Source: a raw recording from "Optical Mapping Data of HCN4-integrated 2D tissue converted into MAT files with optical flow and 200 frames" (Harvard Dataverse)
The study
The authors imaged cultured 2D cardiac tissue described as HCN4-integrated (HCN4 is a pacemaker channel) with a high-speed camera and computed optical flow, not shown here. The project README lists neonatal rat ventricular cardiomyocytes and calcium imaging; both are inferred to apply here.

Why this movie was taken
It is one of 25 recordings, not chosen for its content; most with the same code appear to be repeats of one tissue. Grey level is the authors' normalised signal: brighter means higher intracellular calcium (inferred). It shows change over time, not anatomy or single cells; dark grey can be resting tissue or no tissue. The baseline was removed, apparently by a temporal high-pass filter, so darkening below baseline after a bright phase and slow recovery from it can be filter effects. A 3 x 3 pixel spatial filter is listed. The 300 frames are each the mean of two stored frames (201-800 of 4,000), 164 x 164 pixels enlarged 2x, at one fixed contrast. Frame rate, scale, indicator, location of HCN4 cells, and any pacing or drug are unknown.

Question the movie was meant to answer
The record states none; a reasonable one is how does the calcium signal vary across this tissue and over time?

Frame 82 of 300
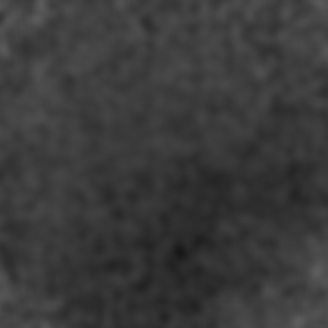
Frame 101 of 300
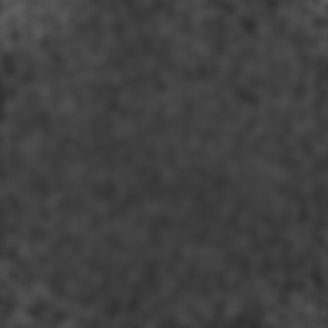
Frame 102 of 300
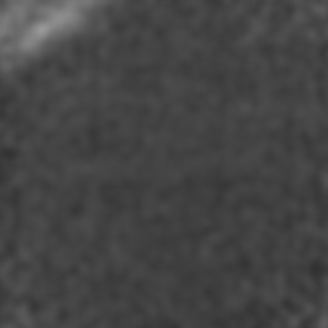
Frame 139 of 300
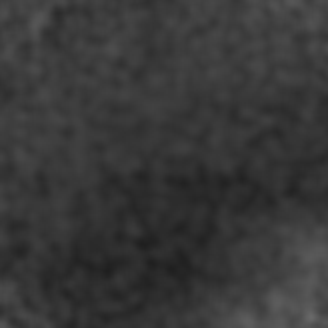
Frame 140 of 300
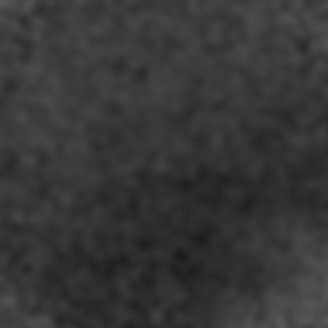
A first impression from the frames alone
The front may advance by ledges that run sideways, strip by strip. Seen: the leading edge is stepped, with blunt ledge ends facing the limb side. Aligned by time since the upstroke, frames 120, 180, 240 and 300 (about 18, 19, 20 and 21 frames into successive beats) show one ledge tip progressively farther along the front, moving mostly sideways with little forward gain. An earlier ledge nearer the starting corner also lies farther along at 112 and 171 than at 52. Established: in anisotropic cardiac tissue with weak side-to-side coupling, excitation runs along cell strands and crosses between them with delays. Inference: strips of aligned cells may fire lengthwise in turn, so the notch may be the largest ledge, not an isolated defect. An oblique smooth front cut by a few short barriers could look similar, and the positions here come from different beats.

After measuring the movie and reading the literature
Stepped heart-cell wave front with sideways-running ledges
The jagged edge of the calcium wave in this one heart-cell sheet is real and its ledges run sideways in every beat tracked; the likeliest reason, resting mainly on one beat that came from the other side, is that the wave travels faster along one near-horizontal axis, as is already known for sheets of aligned heart cells.

Seen: the calcium wave in recording 1218 has a stepped front whose ledges run sideways within single beats. In 16 of 16 tracked beats from three recordings the ledge edge ran toward the right limb; on row 82 it covers 73 px in 9 frames. Activation times repeat to 0.08 frame. All recordings show one sheet (r 0.93-0.97), so nothing is claimed beyond it.

In one beat, the first of recording 1230, the wave reaches the right half from the other side. There the ledge runs left, and a 4.2-frame delay at x=130 falls to 0.2.

Inferred: conduction is faster along a near-horizontal axis, through elongated texture. The deciding tests, cell-orientation staining and more reversed beats, cannot be run here. Comparing the same pixels under both directions gives a ratio of 2.0 in 8 of 8 pairings, but all share that one beat, and the right half carries the effect (2.25 against 1.5 on the left). Simulated isotropic sheets with spots or barriers give 1.0 in 24 of 24 runs; elongated slow strips give 1.25-2.5 and true twofold anisotropy gives 1.25-1.5. The test therefore supports directionality, not its exact size or whether aligned cells cause it.

Results against: between beats 1 and 2 of recording 1230 the ratio is 1.25 with little gain. Homogeneous anisotropic models fit no better than isotropic ones. The slow lines partly turn with the wave (-19 to +11 deg) and are weakly shared on the right (r 0.24), so they are not simply fixed strip borders. Steps are graded: the slowest fifth of pixels carries 39% of the transverse delay, with no single strip width. 'Strip by strip' is too strong. Whether the notch is the largest ledge is open.

Could processing have made it? Averaging two stored frames blurs timing by about a frame but cannot reverse a ledge with the wave, and a 3 x 3 filter has no preferred direction (inference). Camera rows would not turn with the wave as these lines do. Normalisation affects amplitude more than half-maximum timing (inference). The excerpt (600 of 4,000 stored frames) does limit the count of reversed beats. Calcium stands in for voltage, so small delays could include release delays; this is untested.

The record says nothing of this and no associated paper was found. The kind of behaviour is in print: neonatal rat cultures on aligned nanofibres show ratios of 1.4-2.6 and transverse zig-zag propagation (PMC5554264), and elongated obstacles induce anisotropy in simulation (PMC6972912). What is left is a one-beat lead on direction-dependent delays.

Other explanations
(a) Oblique front in isotropic tissue cut by short barriers: about 15%. For: a few strong right-side lines, the jump on row 62, the weak beat 1-2 result, isotropic whole-field fits as good as anisotropic. Against: 0 of 16 barrier simulations gave a ratio above 1.0; the 4.2-frame delay at x=130 falls to 0.2 in the reversed beat.
(b) Isotropic tissue with round slow spots: about 3%. Coherence 0.1 simulated against 0.84 in data; 0 of 8 above 1.0.
(c) Isotropic cells split by many elongated slow strips: cannot be separated from aligned cells here (simulations 1.25-2.5); counted within the best explanation. Its simulated texture was shared between directions (r 0.88-0.91) unlike the data (0.26), a point against fixed strips.
(d) Imaging or processing artefact: under 2%; see full report.
(e) Rate effect: against; period 37-38 (1226) and 59 (main) give the same map, r 0.95.
(f) Direction-dependent conduction or a transient state of 1230 beat 1: about 8%; untested, needs more reversed beats.
(g) Notch as the largest ledge: cannot tell; it closes where ledge and side limb meet.

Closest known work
Nearest: PMC5554264 (opened at matching passages), real and virtual neonatal rat monolayers. Same: optical mapping of neonatal rat ventricular cultures; velocity ratio 1.4-2.6 in 8 aligned-nanofibre samples; zig-zag transverse propagation with pieces of front perpendicular to the overall direction. Differs: known fibre direction, point stimulation, no HCN4. Left as new here: only a reversal of ledge direction in one beat of one sheet.
PMC6972912 (opened at matching passages), simulation: elongated inexcitable obstacles in isotropic tissue induce anisotropy and change wave shape.
PMC6062105 (opened at matching passages), Ex293 monolayers: micro-obstacles delay and merge wavefronts; engineered cells, regular obstacles.
PMC6438583 (not opened, abstract): self-organised conducting pathways.
PMC4459200 (not opened, abstract): aligned cultures conduct fastest along the cell axis.

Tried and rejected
The proposed trace-velocity refutation was not used as a verdict: speed along a line is always the trace speed there, so it cannot separate strips from an oblique front. Homogeneous eikonal fits were inconclusive: RMS for main/1230 beat 1 was 1.30/1.11 isotropic, 1.24/1.24 for ratio 2 at 0 deg, 1.33/1.53 for ratio 2 at -10 deg. Pooled speed by direction (about 5 px/frame vertical, 8-13 horizontal) was set aside because collisions inflate speed. Without the collision mask the ratio is 1.75 and the mismatch larger, 0.205. Main against 1230 beat 2 gives 1.75-2.75 but median direction change is only 2-4 deg, so it is uninformative. Regular strip spacing: not found. Fixed barriers as sole cause: not favoured.

